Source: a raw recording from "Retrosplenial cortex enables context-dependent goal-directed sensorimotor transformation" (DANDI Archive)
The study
Thirsty head-fixed mice can earn water by licking within 1 s of a 3 ms single-whisker deflection, but only during one of two background noises, alternating every 20 trials; licking after a 10 ms tone is always rewarded. The authors ask how context changes cortical activity flow from sensation to movement.

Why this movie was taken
One of many sessions, not chosen for its content. Awake mouse RD055, left dorsal cortex through cleared skull, widefield; single cells unresolved. GCaMP6f in layer 2/3 excitatory neurons (line inferred): brighter means more population calcium, but blood volume and movement also alter brightness. One dF/F panel, -1.5% (black) to +3.6% (white), each pixel's 25th percentile subtracted, no haemodynamic correction; 15 raw frames averaged per frame (0.15 s), 0-29.85 s. Raw pixels 27.8 µm, enlarged 2x. Anterior right, lateral up, midline bottom; top right corner outside brain. Pink noise (whisker rewarded). Whisker 2.9, 13.9, 22.0 s (first licks ~3.4, 14.2, 22.7 s); tone 29.5 s (lick ~29.8 s); all watered; other movements unlisted. Approximate atlas positions (x from left, y from top, %): whisker S1 (36,42), whisker S2 (34,26), auditory (26,18), tongue/jaw S1 (61,41), tongue/jaw M1 (74,52), anterolateral motor (80,66), whisker M1/M2 (70,81), retrosplenial (43,90).

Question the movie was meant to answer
Does cortical brightness change around stimuli and licks, where and when, and does it change at other times?

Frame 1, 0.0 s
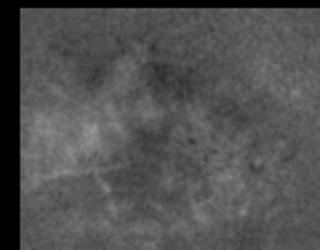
The left dorsal cortex is between trials and weakly, unevenly active, with no stimulus due until the whisker deflection at 2.9 s. Most areas sit close to their own low reference level. Posterior cortex, probably visual areas, is slightly raised, while patches beside auditory cortex and lateral somatosensory cortex, anterior to whisker S1, are lower. Whisker S1 and the tongue/jaw and anterolateral motor areas do not stand out. This mottling probably reflects ongoing activity in an awake brain, though one frame cannot separate it from slow changes in blood volume. The thin branching lines in posterior cortex are most likely surface vessels, whose signal follows blood or movement rather than spiking.

GCaMP6f in layer 2/3 excitatory neurons reports calcium entering as populations fire, summed over many cells and their neuropil. In other work, a whisker deflection reaches contralateral S1 through brainstem and thalamus, then spreads to S2 and whisker motor cortex. Licking engages tongue/jaw and anterolateral motor areas, often within much broader activation.

Pink noise makes the whisker deflection worth a lick here, so this movie can test how sensory activity is followed by movement-related activity. Without the unrewarded context, it cannot show what context changes.

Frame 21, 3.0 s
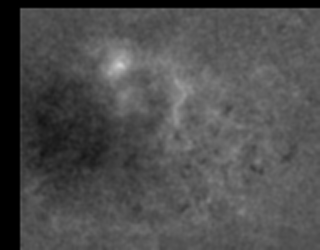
Whisker sensory cortex is now responding to the deflection delivered about 0.1 s earlier: a compact focus stands out near whisker S2, with a slightly weaker, broader rise at whisker S1. Thalamic input probably drives both, with S1 also exciting S2. The stronger S2 signal does not mean S2 fired first, because averaging over 0.15 s hides their order and the two areas started from different levels. This precedes the first lick at about 3.4 s, and tongue/jaw and anterolateral motor areas show no distinct focus yet.

Cortex was far from quiet beforehand. Raised patches appeared and faded in posterior, somatosensory and lateral frontal cortex, then whisker cortex fell well below its surroundings at 2.0 s. A small focus at 2.5 s, just posterior to the present S2 focus, came before the stimulus, so nearby activity can arise spontaneously or with unlisted movement. Compact, quick foci like that one favour neuronal firing. Speed alone does not: in mice carrying calcium-insensitive GFP, blood and movement change broad signals within half a second, so the wide troughs, including the now darker posterior cortex, could be either.

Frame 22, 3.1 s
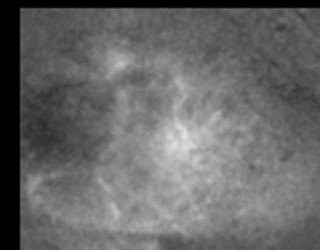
Cortical activity has spread from whisker sensory cortex into a broad medial territory, still before the first recorded lick at about 3.4 s. The strongest new focus lies anteromedial to whisker S1 and posteromedial to tongue/jaw S1, probably in limb somatosensory cortex. Whisker cortex has not fallen silent: the S2 signal holds its level and whisker S1 climbs further, most at its medial side, but both stand out less because the surroundings have risen too.

The whisker M1/M2 region rises with this broader field, but neither it nor tongue/jaw or anterolateral motor cortex forms its own focus, so a direct relay from whisker S1 to motor cortex cannot be singled out. Much of the field may not be calcium at all. A mouse expressing calcium-insensitive GFP brightens just as broadly about 0.25 s after a rewarded deflection and before licking, with the same sharpening of posterior vessels, so early body movement probably shifts the brain or its blood. The compact limb focus exceeds that background and is better explained by firing, perhaps with a paw or postural movement while preparing to lick.

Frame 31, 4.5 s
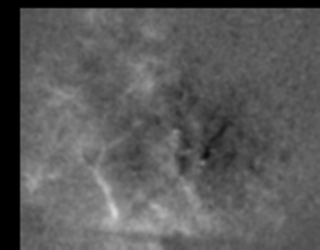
Limb somatosensory cortex fires in a strong burst around the first lick, then its signal decays to near its starting level. The focus roughly doubles in area by 3.3 s, just before the lick at about 3.4 s, although 0.15 s averaging leaves the gap uncertain. It then shrinks to two lobes, possibly forelimb and hindlimb, and fades over about a second. A paw or postural movement with the lick would explain this, although the anterior edge may include tongue/jaw S1.

Whisker S1 drops below its surroundings by 3.3-3.5 s, stays low until about 4.1 s and then recovers. It was already low before the deflection, so this is mostly a return to that state; suppression after the response or competing blood changes may deepen it. At 4.1 s a weaker focus appears anterolateral to it, perhaps face cortex engaged by drinking; anterolateral motor cortex still forms none.

By 4.5 s the anterolateral edge of the limb area, toward tongue/jaw S1, is dark, with a branching vessel darkening progressively since 3.9 s. Activity-driven vessel dilation, bringing more light-absorbing blood, probably contributes, so this darkness is not proof of neuronal silence.

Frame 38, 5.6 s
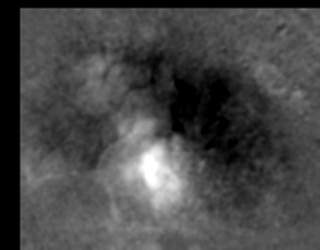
Cortex fires again with no scheduled stimulus, first in whisker S1 territory and then more medially. A broad rise at 4.8 s sharpens by 5.1 s into a focus at the medial side of whisker S1, while the territory medial to it rises diffusely. As that focus fades, a stronger one ignites medially within 0.15 s, at 5.6 s, probably in hindlimb or trunk somatosensory cortex. The order suggests an unlisted movement, such as whisking followed by a postural shift, sending touch and body-position feedback to each area in turn; spontaneous activity remains possible. Slight brain movement probably accompanies it but cannot easily explain such a compact focus.

Tongue/jaw S1 and its surroundings, meanwhile, darken to the display floor. Vessels darken first and the tissue between them follows, about 2 s after the first lick. That favours increased blood volume after drinking-related activity, although reduced firing may contribute. Dilation could therefore be masking continuing orofacial activity.

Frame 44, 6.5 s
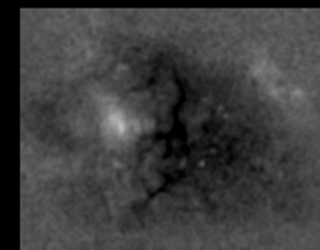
Activity in limb or trunk somatosensory cortex is ending, while whisker S1 stays active and outlasts it, with no scheduled stimulus. The medial burst fades steadily after 5.6 s and is nearly gone by 6.5 s, consistent with brief firing followed by calcium clearance and GCaMP6f decay. The weaker focus at the medial side of whisker S1 persists, then concentrates posteriorly from 6.3 s. Continued whisking or contact shifting to other whiskers could explain this, although whisker movements are unlisted and spontaneous firing remains possible.

Surface vessels beneath the fading limb burst become visible by about 6.0 s and strikingly dark by 6.5 s, repeating the delayed darkening after the first lick. That supports activity-driven dilation, although the loss of calcium signal around and beneath them adds to it.

Tongue/jaw S1 tissue meanwhile recovers from the display floor, while its large vessel stays dark. Blood may be clearing from the fine vessels first, but returning neuronal activity could also contribute. Anterolateral motor cortex still forms no focus.

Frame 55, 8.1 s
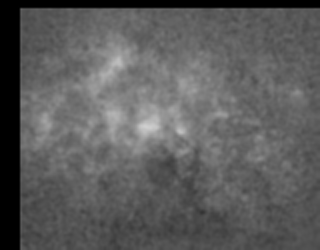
Much of dorsal cortex loses its signal together and then regains it, with no scheduled stimulus. The whisker S1 focus collapses after 6.5 s. Limb and trunk cortex darkens to the display floor by 6.8 s, and whisker S1 and a posterior band follow by 7.0-7.2 s. Most areas recover within 0.3 s, by 7.5 s, limb cortex last. A shared pause in firing could do this, with dilation after the earlier bursts deepening the trough. The speed does not prove it, because a mouse with calcium-insensitive GFP in the same task shows broad troughs that fall and recover at least as fast, through blood or movement. The floor hides the true depth here.

From 7.5 s a focus builds at the medial edge of whisker S1, joined by 8.1 s by patches in posterior whisker S1, posterior visual cortex and near S2. Their sharp, local shape makes renewed firing the better reading. Synchronised excitation after the pause, or unlisted whisking, could explain it. S2-area activity therefore does not by itself signal a deflection. Anterolateral motor cortex shows no strong focus.

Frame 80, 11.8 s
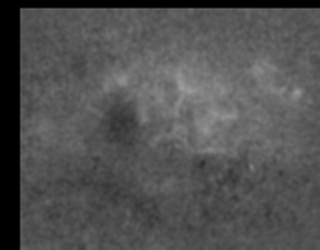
Spontaneous activity moves from somatosensory toward posterior cortex, then subsides, with no scheduled stimulus. The medial whisker S1 focus strengthens and extends into limb cortex by 8.7 s. By 9.3 s firing is strongest in medial whisker S1, exceeding the brief deflection response, with a broad posterior and medial rise. Unlisted whisking with a postural change could drive this. By 9.9 s whisker S1 has dropped; retrosplenial and far posterior cortex are raised, although vessel-like lines there suggest blood or movement contributes. Medial whisker S1 fires again at 10.4 s. Posterior cortex, probably visual, brightens broadly at 10.7 s and dims by 11.3 s. A travelling wave or an arousal change could explain this sequence, but separate local events are possible.

Whisker S1 and cortex medial to it darken briefly at 11.1 s, and by 11.8 s a compact dark patch covers medial whisker S1, near the earlier focus. Its local shape, without a clear vessel inside, makes a pause in firing plausible, but delayed dilation may contribute. Tongue/jaw S1 is modestly raised, a lateral frontal patch peaks at 11.6-11.7 s, and anterolateral motor cortex forms no focus.

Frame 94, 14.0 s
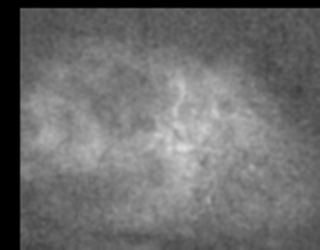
Cortex enters the second whisker trial already active, then brightens broadly within about 0.2 s of the 13.9 s deflection and before the first lick at 14.2 s. The strongest rise is again in limb somatosensory cortex, extending medially toward whisker M1/M2, with posterior cortex also raised. The repetition strengthens the link to the trial, perhaps through arousal or preparatory movement. Sharp vessel edges suggest brain movement contributes, and a mouse with calcium-insensitive GFP also brightens broadly this soon after a rewarded deflection, so only the limb excess over its surroundings points clearly to firing. Whisker S1 rises from a low state without standing out, and S2 forms no compact focus. A sensory response may be hidden in the broad rise, or depend on the activity beforehand. Anterolateral motor cortex still forms no focus.

Beforehand, the whisker S1 trough deepened and widened by 12.2 s, then largely recovered by 12.6 s, as a transient pause in firing would, although blood changes may add to it. Probable visual cortex became strongly active at 12.6 s, and activity reached toward lateral whisker cortex at 12.9 s. Tongue/jaw S1 and nearby cortex rose from 13.2 s, so that rise cannot be caused by the deflection; unlisted facial movement or spontaneous activity is plausible.

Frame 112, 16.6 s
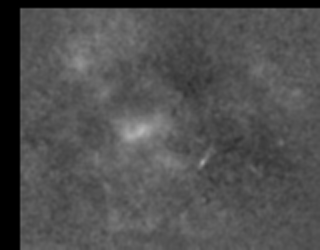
Limb or trunk somatosensory cortex again bursts during the lick period, after whisker S1 has responded briefly and fallen back. At 14.1 s, about 0.2 s after the deflection, medial whisker S1 rises above its surroundings by roughly the amount seen in the first trial, inside a much broader brightening, so a whisker-evoked response is likely but less distinct. By 14.4 s whisker S1 is low again. This resembles the first trial, but medial whisker S1 was equally low just before the deflection, so it need not be a new suppression. The limb burst is strong at 14.7-14.9 s and largely gone by 15.3 s. This second peak comes after the first lick and could carry movement feedback during drinking. Sharp vessel and midline edges, present until 16.2 s, suggest the brain also shifted with this behaviour.

A focus near auditory cortex appears by 14.8 s, becomes diffuse, then returns at 15.8-16.2 s; lick or water-delivery sounds could drive it, as could spontaneous activity. Tongue/jaw S1 darkens by 15.8 s, again lagging licking as blood volume would. By 16.6 s the broad activity has subsided, and medial whisker S1 fires anew without a scheduled stimulus, possibly from whisking. Anterolateral motor cortex still forms no focus.

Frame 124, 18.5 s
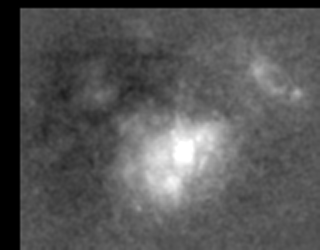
Limb somatosensory cortex now fires in a very strong burst, four seconds after the last trial's first lick and with no stimulus due until 22.0 s. It rises diffusely at 18.1 s, then within 0.4 s its core reaches the display ceiling, with a second medial lobe that may separate forelimb from hindlimb. Activity also reaches medial whisker S1. A vigorous unlisted paw or postural movement, with sensory feedback and motor-related input, is the likeliest cause; spontaneous firing remains possible. Similar bursts in both trials therefore cannot be assigned specifically to the stimulus or licking.

The medial whisker S1 focus had faded by 17.2 s as posterior, probably visual, cortex became active. That activity collapsed between 17.9 and 18.1 s, while limb cortex rose, and the surroundings of S2 and auditory cortex darkened too. Opposite changes in neighbouring areas fit a shift in firing, perhaps with behavioural state, better than a shared blood or movement change, although neither is excluded. A curved lateral frontal patch brightens in the same outline seen several times before. Mice with calcium-insensitive GFP show similar patches there, so movement may produce it; anterolateral motor cortex still forms no focus.

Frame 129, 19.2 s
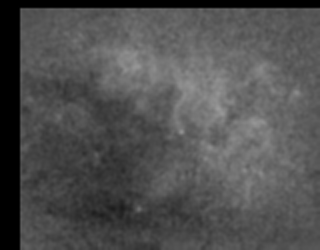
The limb burst ends almost as abruptly as it began. Its intense core loses about half of its rise within 0.15 s and most of it within 0.3 s, and is close to its surroundings by 18.9 s, while the medial lobe lingers faintly to 19.1 s. Decay this fast suggests that firing stopped around the peak, with calcium clearance setting the tail, as after one brief movement.

Activity then shifts outward. Posterior and lateral cortex rise together by 19.1 s, but at 19.2 s posterior cortex and whisker S1 darken within one frame. Lower firing would explain this, although blood and movement can change a broad signal as quickly and are not excluded. The area around S2 stays raised, as does a band from tongue/jaw S1 through tongue/jaw M1 toward whisker M1/M2, including anterolateral motor cortex without a separate focus there. Unlisted licking, chewing or other facial movement could engage this band, or it may be spontaneous. The bright vessel line beside tongue/jaw S1 hints at slight brain movement, which cannot easily explain the whole band.

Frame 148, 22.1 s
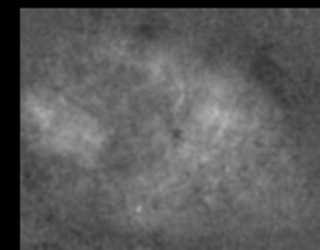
Cortex meets the third deflection already active, after an unscheduled lateral frontal event whose source is uncertain. A lateral frontal patch reaches the display ceiling at 20.7 s, its strongest brightening yet, while a weaker halo spreads over neighbouring cortex. Orofacial or lateral cortex could be firing, perhaps with a jaw or tongue movement. But the patch keeps one outline whenever it brightens, lies near the edge of the imaged brain, and turns dark in earlier trials as lick-period vessel edges sharpen. In a mouse with calcium-insensitive GFP a patch in the same place brightens and darkens by similar amounts, so movement is as likely a cause. Its dimming at 21.6-22.1 s may likewise reflect movement rather than dilation.

Probable visual cortex reverses from well below its surroundings at 19.6-20.0 s to strong activity by 21.6 s, perhaps through a state change. Limb cortex rises more modestly at 21.1 s.

About 0.1 s after the 22.0 s deflection, whisker S1 and S2 show no compact response like the first trial's; ongoing activity may hide or reduce it. Tongue/jaw S1 and adjoining cortex form a focus before the 22.7 s lick, but anterior activity was already raised at 21.6 s, so neither deflection nor lick preparation can be assigned as its cause.

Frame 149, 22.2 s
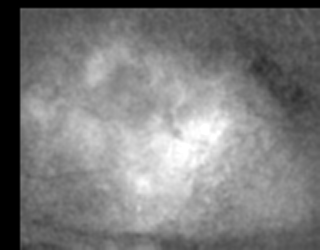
Limb somatosensory cortex and its neighbours fire in a strong burst about 0.2 s after the third deflection, well before the first lick at 22.7 s. Within one frame the earlier focus near tongue/jaw S1 expands medially and posteriorly to the display ceiling, with a separate posteromedial lobe, probably hindlimb or trunk. All three trials now show this rise about 0.2 s after the deflection, while first licks follow it by roughly 0.2 to 0.5 s. That ties its timing better to the deflection than to the lick itself. A startle-like or preparatory postural movement, or arousal, could drive it, although similar bursts occurred without stimuli. The widespread part may be movement or blood, because a mouse with calcium-insensitive GFP brightens broadly with the same delay, also before its first lick. The limb focus stands out beyond that.

Whisker S1 brightens by about 1%, but less than its surroundings. A compact patch between whisker S2 and auditory cortex, slightly posterior to the first trial's S2 focus, becomes active. It may be a delayed whisker response, but it is not specific to the deflection. Whisker M1/M2 and anterolateral motor cortex join the broad rise without separate foci. Sharper vessel and midline edges suggest slight brain movement; the lateral frontal patch stays dark.

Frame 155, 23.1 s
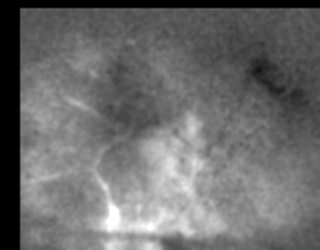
Limb somatosensory cortex, probably its forelimb part, reaches the peak of its burst before the mouse licks and decays through the lick. The core saturates the display at 22.4-22.5 s and shrinks by 22.6 s, yet it still holds about four fifths of its rise when the first lick comes at 22.7 s, and about a third at 23.1 s. The onset and peak therefore cannot be feedback from drinking, although the tail could include some. A preparatory paw or postural movement fits better, although the edge of the focus may include tongue/jaw S1. The posteromedial lobe fades sooner, from 22.4 s, so the two areas are not locked together.

Whisker S1 falls below its surroundings from 22.4 s and stays low. Here the fall starts from a level close to its surroundings, so it is a real drop after the deflection, unlike the earlier trials, where whisker S1 was low beforehand. Suppression and blood changes remain inseparable. Far posterior cortex is raised until 22.9 s, then fades.

Surface vessels and the midline edge brighten progressively into licking, probably through brain displacement, so the retrosplenial rise beside them is not reliable evidence of firing. Anterolateral motor cortex forms no focus.

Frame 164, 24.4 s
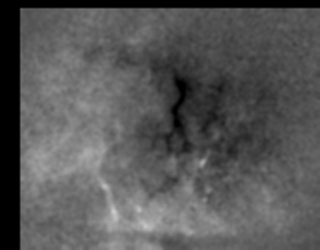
The blood response now overtakes the calcium signal in limb and tongue/jaw somatosensory cortex. The remaining limb activity fades between 23.4 and 24.0 s. A branching surface vessel at its lateral edge then darkens from about 23.7 s, becoming darkest by 24.4 s as its tributaries and the tissue toward tongue/jaw S1 follow. Beginning over a second after the burst peaked, this repeats the sequence of the first trial and fits activity-driven dilation, which could mask any continued drinking-related firing. A mouse with calcium-insensitive GFP darkens in the same territory after licking, as a blood response should.

A compact focus fires between auditory cortex, S2 and posterior whisker cortex at 23.4 s and is nearly gone by 23.7 s. It comes about 0.7 s after the first lick, at a similar delay to the focus in the second trial and a few tenths of a millimetre from it. That partial repeat makes licking or water sounds, or facial touch, plausible, but spontaneous activity remains possible.

Whisker S1 recovers from its trough by 24.4 s as posterior cortex rises mildly. The lateral frontal dark patch comes and goes with the sharpened vessels and is faint by 24.4 s, which suits brain movement better than blood recovery; anterolateral motor cortex still forms no focus.

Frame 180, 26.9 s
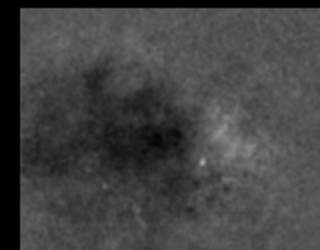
Whisker S1 fires spontaneously, draws in limb cortex, then falls into a broad trough, with no stimulus due until the tone at 29.5 s. Two foci appear at its medial and anterior edges at 24.9 s. By 25.6 s activity spans whisker S1 and limb somatosensory cortex, and at 26.1 s it forms a crescent across whisker S1. Whisking with a postural movement could drive this, though neither is listed. Limb and posterior cortex darken by 26.4 s while whisker S1 still fires; it follows by 26.9 s. This area-by-area loss favours reduced firing in each, with dilation probably deepening it. Its speed is no guide, because blood or movement can darken cortex as fast.

The large vessel's dark signal peaks around 24.9 s and clears by 26.1 s, as expected when dilation subsides. Retrosplenial and midline brightness fades too, suggesting the brain settled as movement eased.

By 26.9 s a modest band spans tongue/jaw M1. Orofacial movement or spontaneous firing could explain it, and blood recovery may contribute; anterolateral motor cortex forms no focus.

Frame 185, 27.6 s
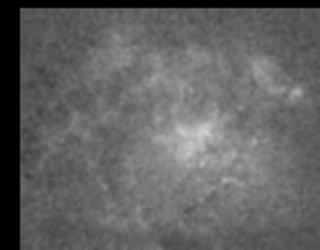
Cortex leaves its trough region by region, then limb somatosensory cortex fires again, with no stimulus due until the tone at 29.5 s. Posteromedial cortex, probably visual with some retrosplenial, brightens within one frame at 27.0 s and largely fades by 27.2-27.3 s. Lateral somatosensory cortex around and anterior to S2 rises next, and by 27.4 s joins the tongue/jaw M1 band in an arc around a shrinking trough in medial whisker S1. That trough then disappears within 0.15 s as probable forelimb cortex forms a focus. A staggered recovery of this kind favours firing resuming area by area, although blood clearance and slight brain movement may contribute to the broad brightening.

The lateral frontal patches also brighten at 27.6 s, in the outline of the 20.7 s event but weaker. The fixed outline shows a recurring source without telling cortex from movement at the brain's edge. An unlisted paw and orofacial movement could engage both areas; a spontaneous wave is possible, but the sequence does not prove spread between neighbours. Anterolateral motor cortex still forms no focus.

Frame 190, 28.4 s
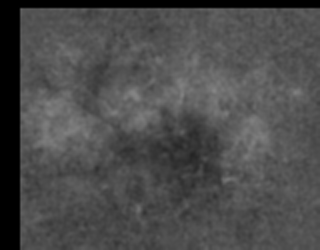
Whisker S1 fires a sharp, spontaneous burst while limb somatosensory cortex goes quiet, with the tone still over a second away. The limb focus fades from 27.6 s. At 27.9 s a compact focus appears at the medial edge of whisker S1 within one frame, near the display ceiling. It loses much of its signal by 28.1 s and is faint by 28.4 s, as expected from brief firing followed by calcium clearance. So compact and quick a rise is hard to explain by blood or movement. The lateral frontal patches peak at 27.8-27.9 s in the same outline as at 20.7 s; an unlisted whisker and facial movement could engage both areas, or could simply shift the brain's edge there.

Lateral posterior cortex, probably visual, peaks at 28.1 s as posteromedial cortex darkens. That trough partly recovers by 28.4 s while limb cortex darkens further. Such opposite changes between neighbours fit a regional pause in firing, with dilation after the limb burst possibly contributing. A modest patch remains near tongue/jaw M1; anterolateral motor cortex forms no focus.

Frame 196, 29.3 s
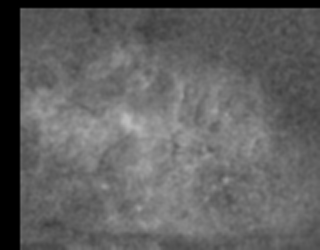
Dorsal cortex brightens broadly just before the 29.5 s tone, so the tone cannot be the cause. The trough first moves posteriorly: by 28.7-28.8 s S2, posterior whisker S1 and lateral posterior cortex have darkened, while tissue between whisker and tongue/jaw S1 and a patch near tongue/jaw M1 stay raised. Recovery then starts posteriorly. By 29.1 s probable visual cortex and whisker S1 are active, with a separate focus further medially, perhaps in trunk or posterior parietal cortex, while limb cortex remains low.

At 29.3 s the limb trough vanishes within one frame as signal fills most medial and central cortex, strongest in a compact whisker S1 focus. Unlisted whisking with a postural movement, or an arousal change, could drive this. The midline and vessel edges sharpen simultaneously, as they do when a mouse with calcium-insensitive GFP moves and brightens just as broadly. The wide rise may therefore be largely movement, which explains the compact whisker focus poorly. Anterolateral motor cortex forms no separate focus, and the lateral frontal patch darkens, again as with movement. Any tone response must now be judged against this raised starting level.

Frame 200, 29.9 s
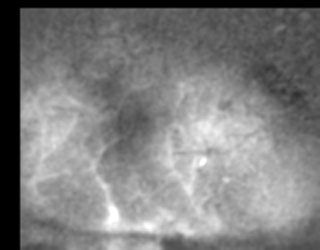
Limb somatosensory cortex fires around the 29.5 s tone, and the signal extends into tongue/jaw and frontal cortex before the lick near 29.8 s. The limb focus appears by 29.4 s, at or before tone onset given 0.15 s averaging, so the tone is not clearly its cause. By 29.6-29.7 s the focus has moved anteriorly toward tongue/jaw S1 and M1. Lick preparation or a postural movement could drive this; auditory cortex shows no distinct tone response. Medial frontal cortex anterior to whisker M1/M2 rises gradually, and the anterolateral motor area joins without its own focus.

Whisker S1 loses its focus by 29.4 s and its medial part darkens steadily to 29.9 s, well below its surroundings. A similar fall followed the third deflection, so it does not require a deflection and may accompany movement or behavioural state, with lower firing or blood changes underneath.

Posterior vessels, the midline edge and a tiny intense spot brighten progressively, so the brain is probably moving. In a mouse with calcium-insensitive GFP, retrosplenial, posterior and medial frontal cortex brighten strongly in the same way before and during licking, so those rises here cannot be taken as firing.

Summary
Layer 2/3 populations across left dorsal cortex fire in local bursts almost continually, and whisker and tone trials add to this. The first deflection (2.9 s) excites whisker S2 and, slightly less, S1 by 3.0 s. Limb somatosensory cortex rises at 3.1 s, before the first lick, as it does about 0.2 s after the later deflections (14.0, 22.2 s). Around the tone (29.3-29.9 s), signal extends from limb into tongue/jaw and frontal cortex as whisker S1 darkens, beginning before the tone.

Similar bursts arise without scheduled stimuli: whisker S1 at 9.3 and 27.9 s, limb or trunk cortex at 5.6 and 18.5 s. Unlisted movement, arousal or spontaneous dynamics could drive them. Mice with calcium-insensitive GFP in the same task set the limits. They brighten broadly within about 0.25 s of a deflection, show troughs as fast as those near 7 and 26.9 s, and have a lateral frontal patch like the one at 20.7 s. Broad changes here may therefore be blood or movement; quick, compact foci are better evidence of firing. Surface vessels darken a second or more after strong activity, as at 6.5 and 24.4 s, probably through dilation.

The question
Partly. Brightness clearly changes around stimuli and licks: whisker S2/S1 at 3.0 s, limb cortex about 0.2 s after each deflection (3.1, 14.0, 22.2 s), and tongue/jaw and frontal cortex at 29.6-29.9 s. The third limb burst peaks at 22.4-22.5 s, before the 22.7 s lick, so licking feedback cannot start it, though most of its signal remains at the lick. Brightness also clearly changes at other times, about as strongly (5.6, 9.3, 18.5, 27.9 s).

The movie does not settle cause. Only the first trial shows an isolated whisker response; smaller local rises at 14.1 and 22.2 s sit inside broad brightening. Activity precedes the tone, and blood and movement are uncorrected. No separate anterolateral motor focus appears, and context cannot be compared.

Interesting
1. Whisker S1 is below its surroundings from about 0.4-0.6 s after each deflection and darkens around the tone. Only the third trial and the tone show a clear fall from the level beforehand; in the first two, whisker S1 was already low. The deepest troughs exceed those in GFP mice, so movement-related suppression is possible, but the cause is uncertain. Many trials, sorted by movement and imaged with haemodynamic correction, would test it.

2. The whisker response is most distinct in the first trial, after whisker cortex had dipped at 2.0 s; cortex was more active before the third. Ongoing state may set response size or visibility. Confidence is low with three trials, and whisker S1 was also low before the second. Comparing response with prestimulus activity and whisking over many deflections would test this.

3. Limb cortex fires before licking and in a similar burst at 18.5 s. It may reflect a paw or postural movement that recurs within and outside trials. The bursts are clear and more focal than GFP changes; the movement is a guess. Paw video or muscle recording, with local silencing, would show whether the activity precedes movement and affects licking.

